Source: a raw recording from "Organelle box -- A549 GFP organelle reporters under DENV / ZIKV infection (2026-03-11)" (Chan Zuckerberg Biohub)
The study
Live A549 human lung adenocarcinoma cells, each well carrying one GFP-tagged organelle marker (MAP1LC3B, LAMP1, PNPLA2, RPL36, EDC4 or GOLGA2), were imaged in 3D every 6 h on a spinning-disk confocal under four conditions: two uninfected replicate wells, Dengue virus and Zika virus. The collection allows organelle markers and cell appearance to be compared over time with and without infection.

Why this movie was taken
It is one uninfected control field (well B3), one of 17 control fields with this marker (wells A3 and B3); nobody chose it for what it shows. Left panel: GFP-tagged PNPLA2, a marker for lipid droplets, as a maximum projection that may not span the cells' whole depth, shown with gamma 0.7 and fixed contrast; the brightest parts can saturate. Right panel: label-free phase of the same field, one plane. There are only 4 frames, at 0, 6, 12 and 18 h after the first frame; cells can move, divide or detach unseen between them. Scale 0.353 µm per pixel. Bleaching, drift and focus are not corrected. Fields of one well may overlap and are not independent replicates.

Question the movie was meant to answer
In uninfected cells, how do the PNPLA2 signal (distribution and brightness) and the cells' number, shape and position compare across the four time points, and what, if anything, changes?

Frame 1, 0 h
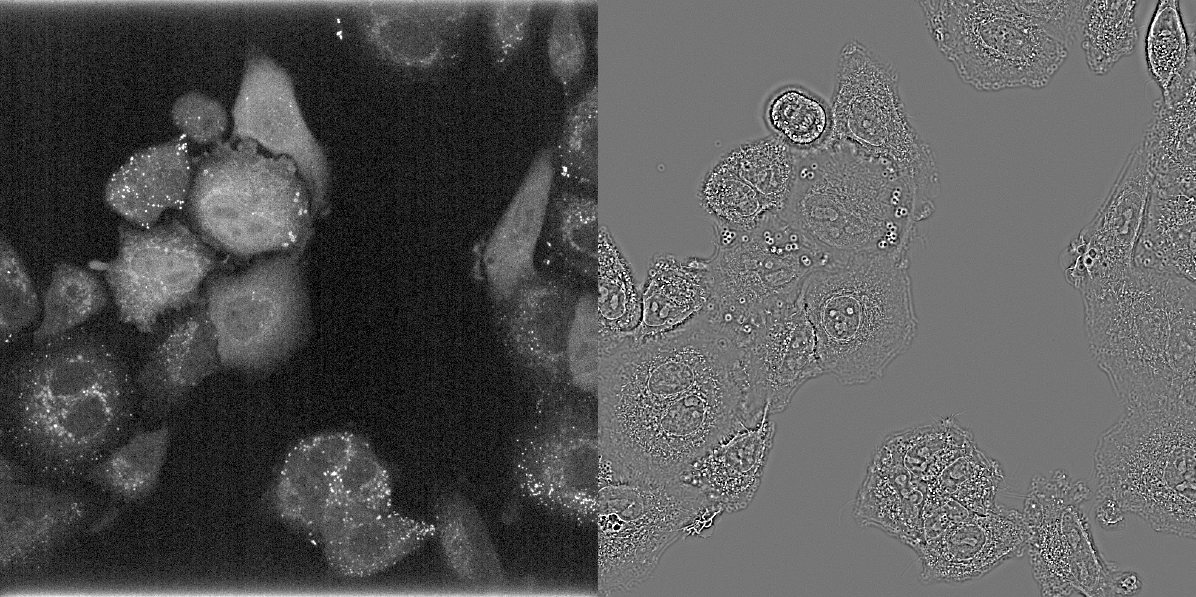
PNPLA2 (ATGL) is the lipase that takes the first fatty acid off stored triglyceride. In hepatoma cells tagged ATGL is mostly cytoplasmic and also coats lipid droplets, where it meets its co-activator ABHD5 and its inhibitor G0S2 (PMC7316345), so its recruitment helps set how fast stored fat becomes fuel or membrane precursor. Dengue and Zika viruses exploit droplets for energy, replication and assembly (PMC7662613). This uninfected field shows how the marker and cells vary without virus.

At the start, the A549 cells form spread islands covering about 60% of the substrate, and neighbours differ in how they hold the lipase. Some carry many bright puncta, notably the island at the bottom and a close pair next to the rounded cell. The tapered cell and the large bright cell beside it hold mostly diffuse protein, suggesting a larger soluble or ER pool. Small spots at that large cell's edge, some of them hollow, coincide with round bodies in phase, consistent with PNPLA2 coating droplets, though not every such body has clear signal. At lower left, puncta gather around the nuclei of a broad cell, probably binucleate. The rounded, refractile cell is probably dividing: two parallel bars inside it look like chromosome sets separating in anaphase. Puncta indicate where the lipase sits, not its activity.

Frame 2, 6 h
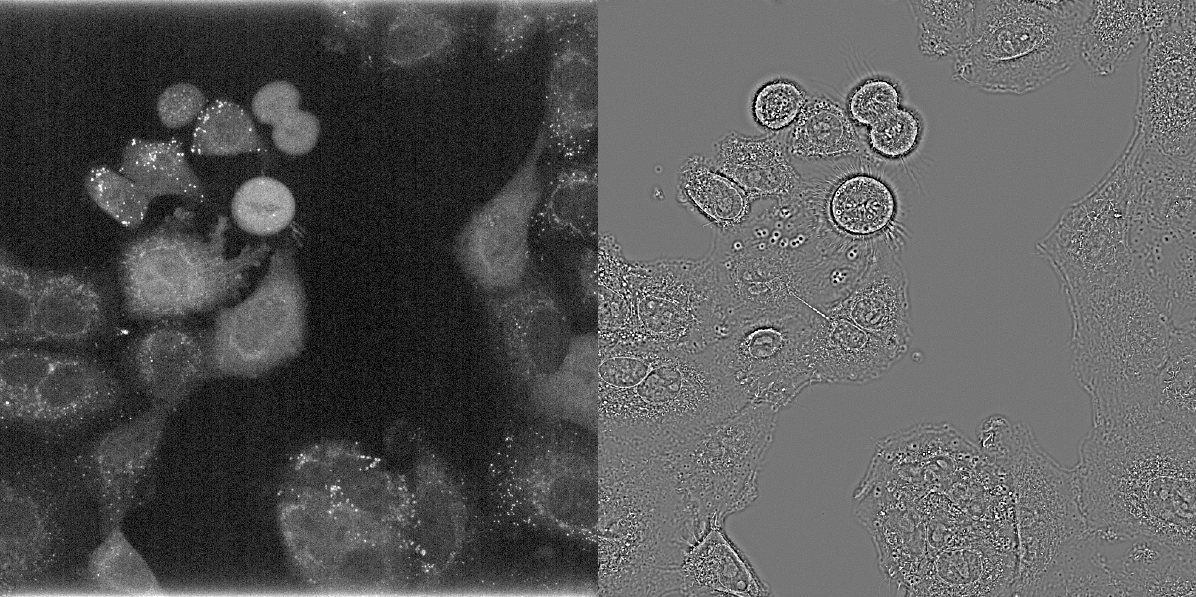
Several uninfected A549 cells are dividing or have just divided, and PNPLA2 shows how mitosis rearranges its soluble pool. A doublet of rounded cells joined at a narrow waist sits where the tapered cell was, probably that cell in cytokinesis, with similar diffuse signal in both halves. The large bright cell has probably become the sphere tethered by retraction fibres. Its darker midline band fits a metaphase plate excluding cytosolic protein. Rounding explains little of its brightness, since it is only about 10-15% brighter than the spread cell before it and the doublet is dimmer than the tapered cell was. The dimmer diffuse cell below, with one nucleus at 0 h, now has two side by side, so it has probably divided unseen.

Three small punctate cells and a rounded one now stand where the punctate pair and the anaphase cell were, fitting completion of that division, with one daughter perhaps still round. In the lower-left binucleate cell, perinuclear puncta have lost about half their signal while its diffuse level is nearly unchanged. Dispersal, lipolysis or focus could explain this, but bleaching alone would not. The bottom island has spread and kept many puncta, with fewer very bright ones.

The earlier droplet reading weakens: similar round bodies remain outside the rounded cell, mostly without clear PNPLA2, so some may be vacuoles or belong to neighbours.

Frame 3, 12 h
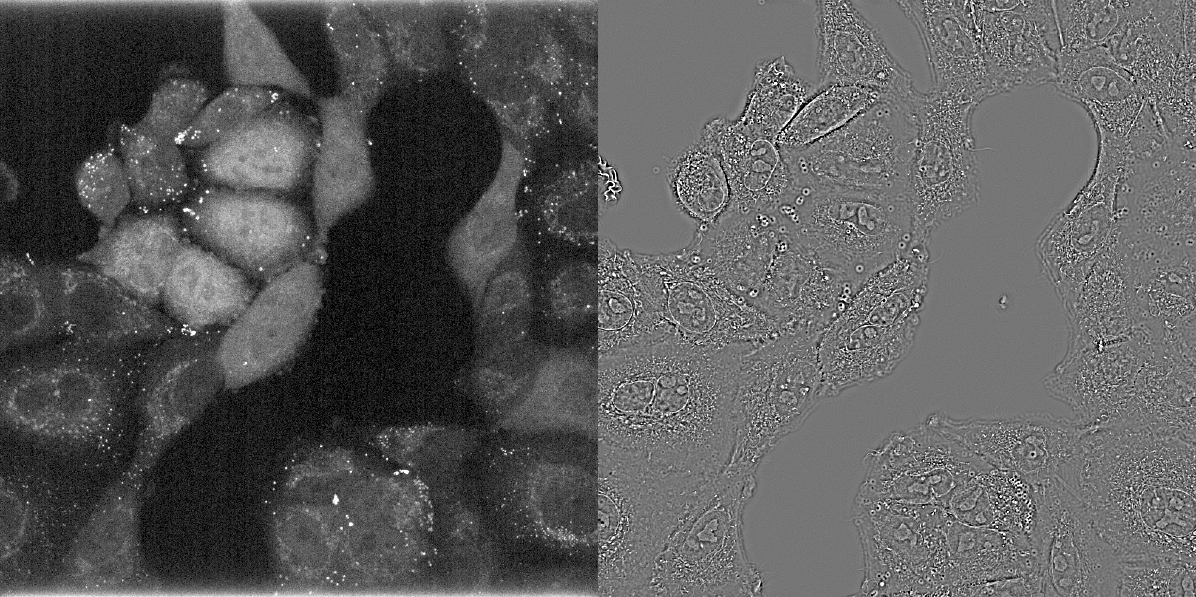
The dividing cells have probably finished mitosis and flattened, and their offspring appear to keep the parental PNPLA2 pattern. Two bright, diffuse neighbours lie where the metaphase sphere was, within about 10% of each other and close to the sphere's own intensity, fitting a roughly equal split of its soluble lipase. The waisted doublet has probably become two of the dimmer, diffuse cells that now bridge the islands across open substrate; they too match each other and their presumed parent. The bright, ragged-edged cell next to the sphere has apparently given way to another bright pair, but its division was not captured. The oblong cell at the free edge holds two nuclei, as the diffuse cell there already did at 6 h.

The small cells still number four, so the rounded one among them has probably re-spread rather than died. Some of their puncta cluster at cell margins, perhaps as grouped droplets. In the lower-left binucleate cell, perinuclear puncta stay visible but at about half their 0 h signal, so the fall seen at 6 h was not a brief lapse. Along the bottom island's right edge, puncta overlie dense phase granules, and in the new bright cells' thin margins puncta again sit on isolated round bodies. Both support droplet association, though other round bodies remain without clear signal.

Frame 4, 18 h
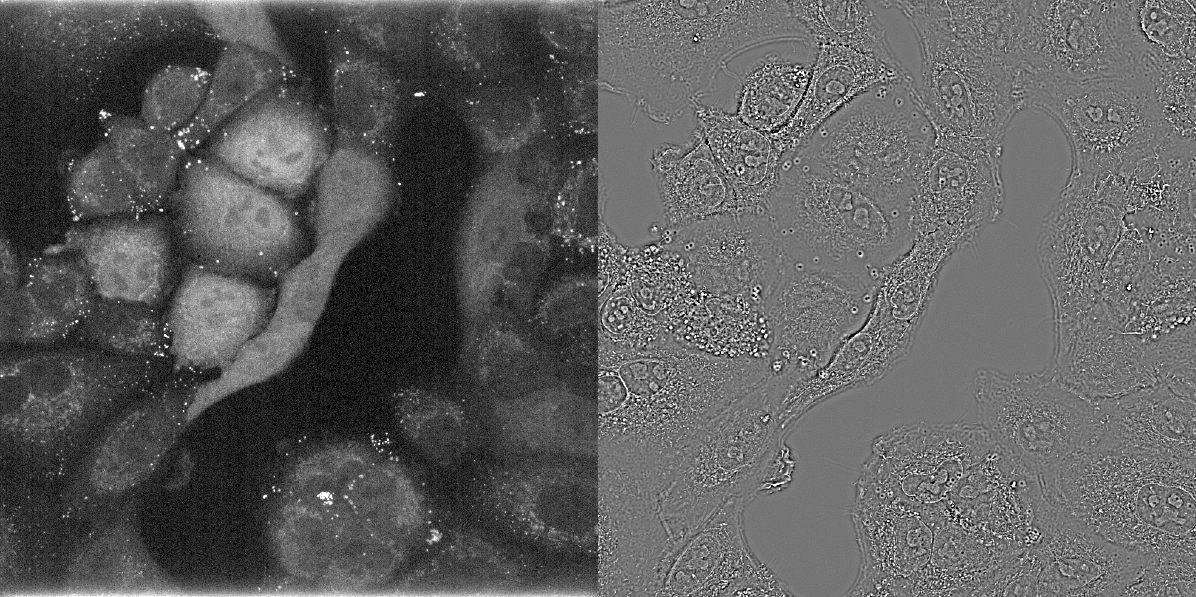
The A549 cells are settling and closing open substrate, with cover rising from about 78% to 88%, while PNPLA2 still differs strongly between neighbours. The four bright cells have spread apart and kept their high diffuse signal. Their nuclei are also filled, with dark patches matching nucleoli, so some tagged protein is probably soluble enough to enter nuclei. A chain of stretched, dimmer cells now lines the free edge; the oblong body below, which already held two nuclei, has drawn out into two cells, so they probably separated after an earlier division rather than dividing now. A broad, thin cell has moved into open space at upper left.

The four small cells remain, with about as many puncta among them as before, but fewer lie inside and more at margins and contacts, suggesting transport more than net loss. At left, cells are packed with refractile round bodies that were much sparser at 12 h, mostly without clear PNPLA2. These could be droplets with little lipase, or vacuoles, and a shift in focus may add to the contrast. The bottom island has lost about half its right-edge punctate signal but keeps a bright central cluster.

So even without virus, puncta rearrange over hours, whereas diffuse level persists in these cells.

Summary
PNPLA2 (ATGL) is the lipase that starts triglyceride breakdown. In other cells it is partitioned between a cytoplasmic pool and the droplet surface, where cofactors tune its activity (PMC7316345). This uninfected A549 field shows both patterns, unevenly shared among neighbours. At 0 h, puncta-rich cells and diffuse, brighter cells form islands separated by open substrate, and one rounded cell is probably in anaphase. By 6 h, one bright cell has rounded with a darker midline band, probably a metaphase plate, a waisted doublet is probably in cytokinesis, and a diffuse cell has gone from one nucleus to two. By 12 h, two similarly bright, flattened neighbours occupy the sphere's site, consistent with roughly equal partition of soluble lipase. Thinner, dimmer diffuse cells begin to bridge the islands. By 18 h, four bright cells have spread and kept their signal, and stretched cells line a narrower gap. Meanwhile puncta shift: a binucleate cell's perinuclear puncta halve by 6 h and stay low, small cells' puncta gather at margins, and the bottom island keeps a central cluster but loses about half its right-edge signal. Puncta report lipase location, not lipolysis.

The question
This movie answers partly. Cell cover rises steadily, from about 60% through 68% and 78% to 88%, by probable divisions, spreading and some immigration. In the best-followed group, seven cells at 0 h become about twelve by 12 h and stay at twelve at 18 h, which fits five divisions completed by 12 h. Some cells round and re-spread, and others elongate along the free edge. Cell-to-cell brightness differences persist at all four times: diffuse cells appear to pass similar signal to their probable daughters, while puncta change in number and position. No uniform rise or fall in PNPLA2 is evident: mean signal over cell area dips by about a tenth at 6 h and then returns near its start. Two other control fields, one from each well, also fill in, with mean signal drifting by less than a fifth. Bleaching, cell thickness, focus and projection depth limit absolute comparison. Six-hour gaps make lineages and puncta movements inferences. One field cannot define the uninfected baseline.

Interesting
First, bright, diffuse PNPLA2 appears to be inherited by neighbouring cells after division (6 to 18 h), with presumed sisters from the two mitoses seen at 6 h within about 10% of each other at 12 h. This could reflect heritable differences in tagged-protein expression rather than metabolic state. I am moderately confident in the pattern but not its cause. Tracking every few minutes, with sorting and regrowth of bright cells, would test it.

Second, in the bright cells, signal fills nuclei and spares nucleoli, visible at 0 h and clearest at 12 and 18 h. Soluble PNPLA2 may enter nuclei, or cleaved GFP may diffuse in. I am fairly confident of the nuclear signal, despite the projection, but not its identity. Single optical sections, immunoblotting for free GFP and staining of native PNPLA2 would help.

Third, round bodies and PNPLA2 match only sometimes: puncta sit on some isolated bodies at 0 and 12 h, yet similar bodies lack clear signal at 6 h, and refractile bodies crowd the left cells at 18 h mostly without it. The bodies could be droplets that gain and lose lipase, or vacuoles, and some puncta could be aggregates or lysosomes. Confidence is low. Neutral-lipid dye with PLIN2 and LAMP1 markers, plus an ATGL inhibitor, would separate these.

